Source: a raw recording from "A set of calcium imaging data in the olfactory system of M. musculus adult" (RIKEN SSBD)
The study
The authors use in vivo two-photon GCaMP imaging in adult mice, from sensory neurons in the nose to mitral/tufted (M/T) cells of the olfactory bulb, to compare activity during nasal airflow and during odors at several dilutions. Narrow strips are scanned at about 28 Hz to follow single sniff cycles.

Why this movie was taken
It is one trial of a concentration series (amyl acetate dilutions, ethyl hexanoate 1:100, a blank). The mouse is tracheotomized and artificially sniffed, one cycle per 0.6 s (inferred). GCaMP3 reports calcium in M/T cells, inferred to be dendrites in glomeruli. Odor: amyl acetate 1:2700 (inferred from the file label). Both panels show the same 473 x 24 µm strip, 0.66 µm per pixel. Top: fluorescence, gray. Bottom: dF/F against the mean of 48-53 s (black no change, red +30%, yellow +80%, white +150% or more, blue -25%, cyan -50%). 202 frames, 0.109 s apart, each the mean of 3 scans, cover 48.0-69.8 s of a 73 s recording. Odor onset is not recorded; about 55 s is inferred for the series. No motion or bleaching correction; the dF/F panel is blurred by 4 µm.

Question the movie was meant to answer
Does M/T fluorescence change around and after the inferred odor time at this dilution, and if so where, when and in which direction, and does it vary with the sniff cycle?

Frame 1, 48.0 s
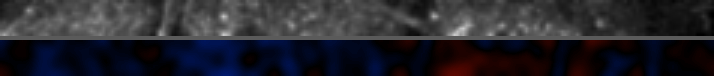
Mitral and tufted cells relay smell from the nose to the cortex. Each sends an apical dendrite into usually one glomerulus, where its tuft receives glutamate from sensory axons that share one odorant receptor. Periglomerular and other local interneurons inhibit those axons and tufts, so an odor can raise calcium in some glomeruli and lower it in others. GCaMP3 reports that calcium, though it responds slowly enough to smooth activity across a 0.6 s sniff. Because the tracheotomized mouse's nasal airflow is driven artificially, every cycle delivers air, and in other work airflow alone can activate sensory neurons mechanically. The trial asks what dilute amyl acetate adds to that rhythm.

The strip is now in its pre-odor state, about 7 s before the inferred onset. Fine-textured neuropil with bright puncta, probably dendritic tufts and cut processes, is divided by dark gaps that may be vessels or glomerular borders. Calcium is near its baseline mean but not uniform: one stretch of neuropil, beginning at the brightest cluster of processes, sits modestly above it, while much of the tissue on the other side of the neighbouring dark gap sits slightly below. This probably reflects ongoing, perhaps airflow-driven, activity differing between glomeruli; one frame cannot separate that from noise or small tissue movement.

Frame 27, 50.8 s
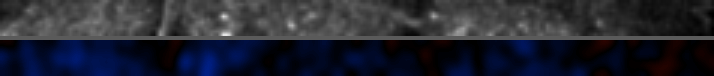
Before any odor is expected, the bulb is already following the airflow. Neuropil along most of the strip brightens and dims together about every 0.6 s: the end neuropil crests at 48.2, 48.9, 49.4 and 50.1 s, roughly 5% above baseline, and sinks about as far below between crests. Each artificial sniff probably drives a small volley of sensory input, although pressure-linked axial movement could add to it. The stretch noted as elevated at 48.0 s belongs to this rhythm: it reaches about 10% at 48.2 s, is back at baseline by 48.4 s and rises again at 50.0 s, so it was no stable glomerular difference.

On top of the rhythm, a block of neuropil about 40 µm wide, bounded on one side by the dark gap with the thin process, rises to about 12% at 49.0 s and 10% at 49.5 s, two successive sniffs. At 49.0 s its neighbours are at or below baseline. Its bright puncta hold position as the whole block brightens, so calcium entry into a shared dendritic compartment, perhaps part of one glomerulus, explains it better than tissue movement. It is below baseline by 49.8 s and about 7% low at 50.8 s. Spontaneous M/T bursting or varying sensory drive could produce such an episode.

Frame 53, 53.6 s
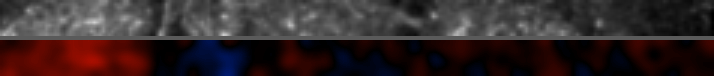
The end neuropil, on the far side of the gap holding the thin process, keeps cycling with the sniff, and its last two volleys are the strongest so far. Its dendrites crest at 51.3, 51.9 and 52.5 s, only about 4-6% above baseline, and then reach about 12-13% at 53.1 s and again at 53.5-53.6 s, with locally higher spots and a shallow trough near baseline at 53.3 s. The larger rise spans about 100 µm, wide for one mouse glomerulus, where the median effective diameter is about 78 µm (PMC12686850), and stops at the gap while processes hold position. Shared dendritic input to one large or two adjacent glomeruli therefore fits better than movement.

The small block across the gap follows a slower course. It is about 10% low at 50.9-51.6 s, climbs sniff by sniff to about 7% at 52.6 s and 11% at 53.0 s, then falls below baseline by 53.5 s as its neighbour peaks. These may be separate glomeruli with differing ongoing drive; lateral inhibition is possible but untested. Dendrites elsewhere keep the same 0.6 s rhythm, and those around the bright cluster turn slightly earlier than the end neuropil. The 53.6 s peak precedes the inferred odor time, so it is probably ongoing activity, though onset is uncertain.

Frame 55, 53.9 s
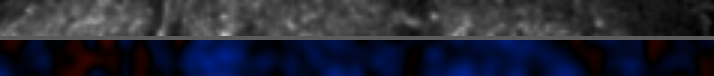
The calcium rise in the end neuropil is collapsing, so it was another sniff-length burst and not the start of a sustained response. These dendrites fall from about 13% above baseline to about 6% in one frame, then to baseline by 53.9 s, about 0.2 s in all. Measured from the 53.3 s trough, the swing lasts roughly 0.6 s, like the smaller cycles before it, which fits airflow pacing. Calcium is probably being cleared as synaptic drive drops. The fall is brisk for GCaMP3, whose decay was about 0.2 s in cultured heart cells (PMC4630588), so the sensor probably blunts an even sharper drop.

Neuropil beyond the gap also slips, to about 5% below baseline, and the small block to about 9% below. A shared trough between sniffs could explain this, as could slight axial brain movement, but the end region's larger fall points to extra local activity there. The small block stays low instead of recovering as its neighbour quiets, so the two are not simply alternating. No odor effect is evident yet.

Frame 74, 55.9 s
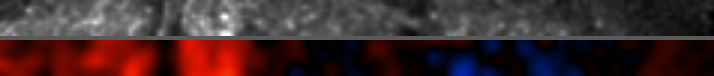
The small block of neuropil beside the thin-process gap now gives the first candidate odor response. It made two more pre-odor rises, to 9% at 54.4 s and 12% at 54.8 s, and was back near baseline at 55.2-55.3 s. Its dendrites then climb to 13% at 55.4 s and about 23% by 55.6 s, dip to 18% and reach 26% at 55.9 s, roughly twice any earlier surge. Amyl acetate reaching receptors that feed this glomerulus could explain a rise so soon after the inferred onset of about 55 s, but persistence must decide.

The end neuropil answers about one sniff later. Its expected crest at 55.5 s barely reaches baseline, and only at 55.9 s do its dendrites jump to about 15%, most strongly beside the gap. Different receptor sensitivities could delay one glomerulus by a sniff.

Beyond the block, the 55.5 s crest also fails: neuropil up to the second gap stays about 5-7% low, and dendrites beyond it sink to about 11% below baseline, locally 25% at the bright cluster, before partly recovering. This dip starts near 55.1 s, before the block rises, so inhibition from the block is an unlikely trigger. A change in airflow as the odor valve switches, other inhibition or axial movement could explain it.

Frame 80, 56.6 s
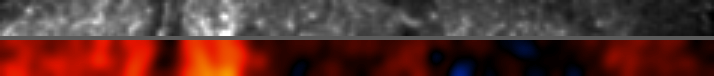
The dendrites of the small block now look more like an odor response: their calcium stays raised from 55.4 to 56.6 s, two sniffs without returning to baseline. It climbs to about 45% above baseline at 56.1 s, sags to 30% at 56.5 s and is back at 41% by 56.6 s, with the bright puncta near 60%. Probably each odor-laden sniff adds glutamate input before the previous calcium, or the slow GCaMP3 signal, has cleared.

The end neuropil swings more completely, peaking at 25% at 56.0 s, dropping to about 5% at 56.4 s and returning to 24% by 56.6 s. That 0.6 s cycle matches the artificial sniff, and the block follows by somewhat less than 0.1 s. Slight axial movement could add to this rhythm, but does not readily explain the block's sustained elevation.

Activity also widens: processes crossing the second gap and neuropil at the far end both reach about 11-12% by 56.6 s, so the response is not confined to the two strongest regions.

Dendrites around the bright cluster dip to about 9% low at 56.3 s and return to baseline as the block rises again, which argues against simple inhibition by the block's activity.

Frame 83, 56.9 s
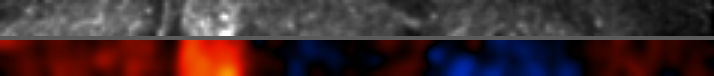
The M/T dendrites complete another sniff-length cycle, and the small block stays elevated through it. Calcium in the end neuropil holds at 25% above baseline until 56.7 s, then drains to 11% by 56.9 s. The block crests slightly later, at 45% around 56.7-56.8 s, and eases only to 37%. Both crests come about 0.6 s after the previous ones and keep the short lag, strengthening the case for sniff pacing. The block's new crest is no higher than its last, so input and clearance may be nearing balance, with a ripple on an odor-like plateau.

Beyond the second gap, dendrites slip from baseline to about 6% below it by 56.8-56.9 s, lowest around the bright cluster and again about 0.6 s after their last trough. The dip begins as the block crests, so delayed inhibition again looks possible. But this tissue already turned slightly ahead of the other regions before odor, so a different airflow phase fits too. Neuropil farther along and the processes crossing the second gap remain raised by about 5-10%, arguing against one uniform brightness change from axial movement.

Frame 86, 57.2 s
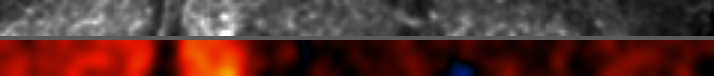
A new sniff-length cycle is starting, with the small block's odor-like plateau beneath it. The end neuropil bottoms out at 9% above baseline at 57.0 s, about 0.6 s after its 56.4 s trough, then refills to 18% at 57.1 s and 23% at 57.2 s. A rise this quick suggests a synchronous volley of sensory input to shared tufts. The block dips only to about 32% at 57.0 s, barely recovers at 57.1 s and reaches 40% at 57.2 s. Its rise therefore still trails slightly, and residual calcium or continued input carries the plateau between sniffs.

Beyond the second gap, dendrites begin recovering by 57.0 s and stand slightly above baseline at 57.1-57.2 s, apart from a spot near the bright cluster. They do so while the block stays high, so sustained inhibition from it is unlikely; a shared airflow rhythm fits better. Because almost all neuropil rises together, slight axial movement may contribute, though the dark part of the gap beside the block does not share the swing.

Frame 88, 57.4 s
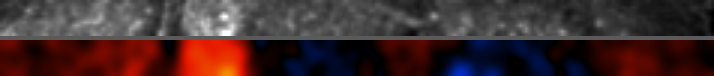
The sniff-driven input is ebbing again, and the two active regions let go of their calcium very differently. Dendrites in the end neuropil fall from 23% above baseline at 57.2 s to 11% at 57.4 s, while the small block eases only from 40% to 36%. Its most active spot, at the bright puncta, peaks near 68% at 57.3 s and stays strongest throughout. Continued odor-evoked firing or residual calcium could sustain the block. GCaMP3's slow decay alone fits less well, because the same sensor falls faster next door.

The whole block crests in the same frame as the end neuropil this time, but its puncta peak one frame later, so the short lag persists at the edge of the time resolution. The block's crest is slightly lower than its last, consistent with a plateau that has stopped growing.

Beyond the second gap, dendrites slip back to about 5% below baseline, deepest at the bright cluster, 0.6 s after their previous trough, and those between the block and that gap sink to just below it. Neuropil at the far end and processes crossing the second gap stay about 7% raised, so the decline is not uniform; airflow phase or local inhibition could explain it.

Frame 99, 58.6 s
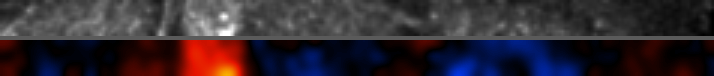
The two active glomerular regions are separating: the small block keeps its odor-like plateau, while the end neuropil is returning to sniff-paced swings around baseline. The block's dendrites ripple between about 26% and 37% above baseline, strongest at the bright puncta, so elevation has now lasted 3 s, or about five sniffs. Continued glutamate input with each odor-laden sniff probably sustains it. Odor may not supply all of it: in the series' blank trial the same block also rises at about this time, averaging 17% for roughly 2 s. Here it stands about twice as high and lasts longer.

The end neuropil still crests near 57.8 and 58.4 s, one sniff apart, but only to 16% and then 10%, and its troughs sink to 2% by 58.2 s. Its odor-evoked component may be adapting or inhibited, leaving airflow drive; slow axial drift or bleaching could contribute.

Dendrites between the block and the second gap stay only 1-5% low, while those around the bright cluster recover only partly before dipping to about 8% low at 58.6 s. Such a small lowering reopens the possibility of sustained inhibition, although drift or reduced excitatory drive remains possible. Processes crossing the second gap stay 5-9% up for most of this time.

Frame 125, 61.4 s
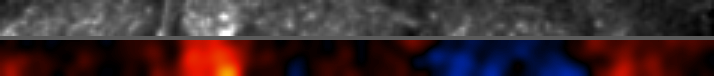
The odor-like plateau in the small block is loosening, although its dendrites still respond at almost every sniff. Crests reach 32-34% above baseline at 59.1 and 59.7 s, but only about 25% at 60.3 and 60.9 s, before 31% returns at 61.4 s. Troughs sink from about 20% to 11% at 60.6 s, with only the bright puncta clearly higher. Less calcium may carry over between sniffs as receptor input adapts or inhibition builds. The low point is not a final loss of drive, since the block recovers.

The end neuropil continues its 0.6 s rhythm, about 8% above baseline at crests and 4% below at troughs, so it is back to swings of pre-odor size. Dendrites between the block and second gap stay a few percent low and rise to about 6% above baseline at 61.3 s, so my suggestion of sustained inhibition there weakens. The rise across the second gap fades from about 7% to 3%.

Around the bright cluster, dendrites rise and fall with the sniff around a mean 5-7% below baseline, even as neighbouring far-end neuropil reaches 10% at 61.4 s. That boundary suggests separate glomeruli and possibly local suppression, though bleaching or drift could contribute.

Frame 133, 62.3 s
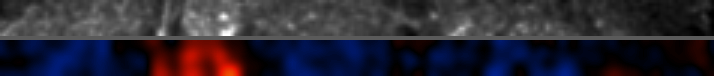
The small block still responds sniff by sniff, but its plateau is giving way to separate pulses. Its dendrites fall from about 30% above baseline at 61.4-61.6 s to 15% at 61.8 s, return to 33-35% at 62.0-62.1 s, and ease to 18% at 62.3 s. Crests 0.6 s apart support a strong volley each sniff with less calcium carried between them, perhaps as receptor input adapts or inhibition shortens firing. The hottest spot at the bright puncta never falls below about 44% and flashes to 74%, so the most strongly driven or most heavily labelled processes probably lie there.

The end neuropil turns first, rising by 61.9 s and fading to baseline by 62.2 s while the block is still high, so the short lag is plain. It swings only from about 4% below to 8% above baseline, much as before odor.

Dendrites around the bright cluster are lowest near 61.6-61.7 and 62.2 s, about 8-10% below baseline, but approach it at 61.9 s, so the suppression suggested at 61.4 s is at least partly phasic. Inhibition following the block's crest or a different airflow phase could explain this. The thin process in the gap stays about 10% raised with little rhythm, from slow calcium in that process or slight tissue drift.

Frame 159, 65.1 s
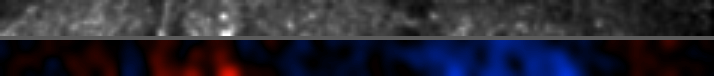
The small block is losing its odor-like response and its dendrites fall back to baseline for the first time since 55.3 s. The sniff pulses start to fail: none stands out near 62.7 s, one more reaches 27% above baseline at 63.2 s with the bright puncta near 60%, and none follows at 63.7 s. The block then drains to 5% by 64.1 s and slightly below baseline at 64.7-64.8 s, and it manages only about 7% at 65.1 s. Sensory input has therefore probably weakened, through odor offset or adaptation. In the ethyl hexanoate trial of this series the same block collapses between about 61 and 62.5 s, so if odor timing is shared, the last pulses here came around or after offset. The bright puncta and thin process stay raised, perhaps from residual calcium or slight drift.

The end neuropil still swings every sniff, from about 7% below to 6% above baseline, so airflow drive seems to persist.

Around the bright cluster, dendrites near baseline at 63.7 s are about 10% low by 65.1 s, around a sniff average of 5-7% low. Because this outlasts the block's strong activity, inhibition from the block explains it less well; bleaching, drift or other inhibitory input remain possible.

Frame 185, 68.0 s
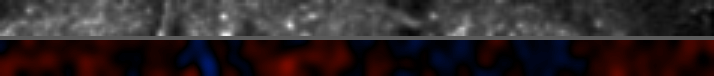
The small block has now given up its odor-like plateau and is close to its pre-odor state. Its dendrites manage one more modest rise, to about 10% above baseline at 66.1-66.2 s with the bright puncta near 33%, then fade until only the puncta stand slightly out at 66.6-67.0 s. By 67.6 s they are about 6% low. Odor offset or receptor adaptation would both remove this drive. At 68.0 s the block stays partly low while neuropil on both sides rises about 4-5%; it behaved this way at 53.6 s too, so post-odor inhibition is not required.

The end neuropil still cycles with every sniff, cresting at 65.6, 66.2, 66.8, 67.4 and 68.0 s at roughly 3-8% above baseline and falling about 4-7% below between. Airflow drive has thus returned to its pre-odor size without the odor-like rise.

Dendrites around the bright cluster follow the same rhythm, near baseline at 65.6, 66.1 and 67.9 s and about 8-10% low in the troughs between. This reversal argues against bleaching as the cause of each dip, although their average remains about 5% low; phasic inhibition, airflow phase or slight axial movement remain possible. The thin process is easing back toward baseline.

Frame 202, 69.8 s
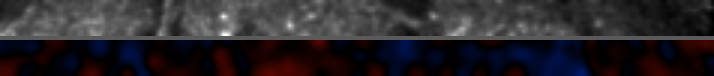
The sustained odor-like response is gone, and the strip closes in sniff-paced swings around baseline. Most neuropil is raised at 68.0 s and lies 4-9% below baseline at 68.3, 68.8-68.9 and 69.5 s, with partial recoveries between: one cycle per 0.6 s. Airflow-driven input probably persists, but the fall spans most of the strip, so axial movement may contribute.

The small block still makes a modest rise of about 10% at 68.6 s and 7% at 69.3 s, within the range of its surges before odor. Its edge punctum stays raised through the troughs, at 20-30%, before easing to about 8% by 69.8 s; residual drive or a slight focus shift could explain this.

Dendrites around the bright cluster dip to about 8% low at 68.8 s yet reach just above baseline at 69.2 s, which again argues against bleaching or lasting suppression as the cause of each dip, and their average is drifting back toward baseline. Overall, the block's 55.4-63 s elevation remains the largest and longest rise, but the end neuropil's briefer 55.9-58 s rise is the other clear odor candidate.

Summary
Sensory axons sharing one odorant receptor excite M/T tufts in a glomerulus; local interneurons inhibit both. GCaMP3 reports the resulting calcium, and artificial airflow paces the input.

Before the inferred odor time, neuropil along the strip already cycled every 0.6 s by about 5% around baseline. The small block surged to 11-12% at 49.0, 53.0 and 54.8 s, and the end neuropil to 13% at 53.6 s. From 55.4 s the block climbed and stayed up, reaching 45% at 56.1-56.8 s with a ripple at each sniff. The end neuropil followed about one sniff later, reached 23-25% at 56.0-57.2 s, drained more fully each cycle, and was swinging around baseline again by about 58.7 s. Processes crossing the second gap and the far end rose by about 10%.

The block's plateau broke into pulses by 61.4-62.3 s. After a last strong pulse at 63.2 s it touched baseline at 64.7 s, probably through odor offset or adaptation; rises of 7-10% continued to 69.3 s. Dendrites around the bright cluster dipped from 55.1 s and then cycled around a slightly lowered mean. At 69.8 s most neuropil was near baseline.

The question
The movie answers it largely. Fluorescence rose most in the small block, from 55.4 to about 63 s, and more briefly in the end neuropil; dendrites around the bright cluster averaged 3-7% low for most of the time after 55 s. All neuropil varied with the sniff, before, during and after the odor time, with regional timing offsets of less than 0.1 s. The blank trial shows the same rhythm, so airflow or ventilation, not odor, sets it. In-plane movement at the sniff frequency is negligible, but axial movement cannot be excluded.

Odor specificity is less certain. In the blank the block also rose, averaging 17% at 56.5-58.5 s against 35% here, so height and duration, not the rise itself, favor odor. The end neuropil peaked at 13% in the blank, 25% here, and 33% and 48% at 1:900 and 1:100, so its brief rise grades with dose. One trial per condition without recorded odor onset or sniff phase cannot prove that amyl acetate caused each change.

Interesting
1. Neighbouring regions separate. The block starts about a sniff earlier and lasts, while the end region is brief but grows with concentration in the other trials. The block does not grow at stronger amyl acetate. In other work many M/T glomeruli respond non-monotonically as inhibition grows with concentration (PMC11908152). I am confident they differ, less sure why. Test: repeat each dilution and the blank in random order, imaging sensory axons and M/T dendrites together.

2. The block changes from a rippling plateau to pulses, then skips sniffs before fading. In the ethyl hexanoate trial this block collapses between about 61 and 62.5 s, so the last pulses may span odor offset. Receptor adaptation, growing inhibition or falling odor could all do this. The change is fairly clear, its cause unknown. Test: record odor concentration and sniff phase, vary odor duration, and block local inhibition.

3. Dendrites around the bright cluster dip near odor onset, before the block rises, and stay slightly low. Their sniff-by-sniff dips also occur before odor, so those need no inhibition from the block. The lasting decrease could be inhibition, altered airflow, or slow tissue drift, of which about 0.4 µm is seen sideways. Confidence is low. Test: add a calcium-insensitive red marker, then block GABA receptors.

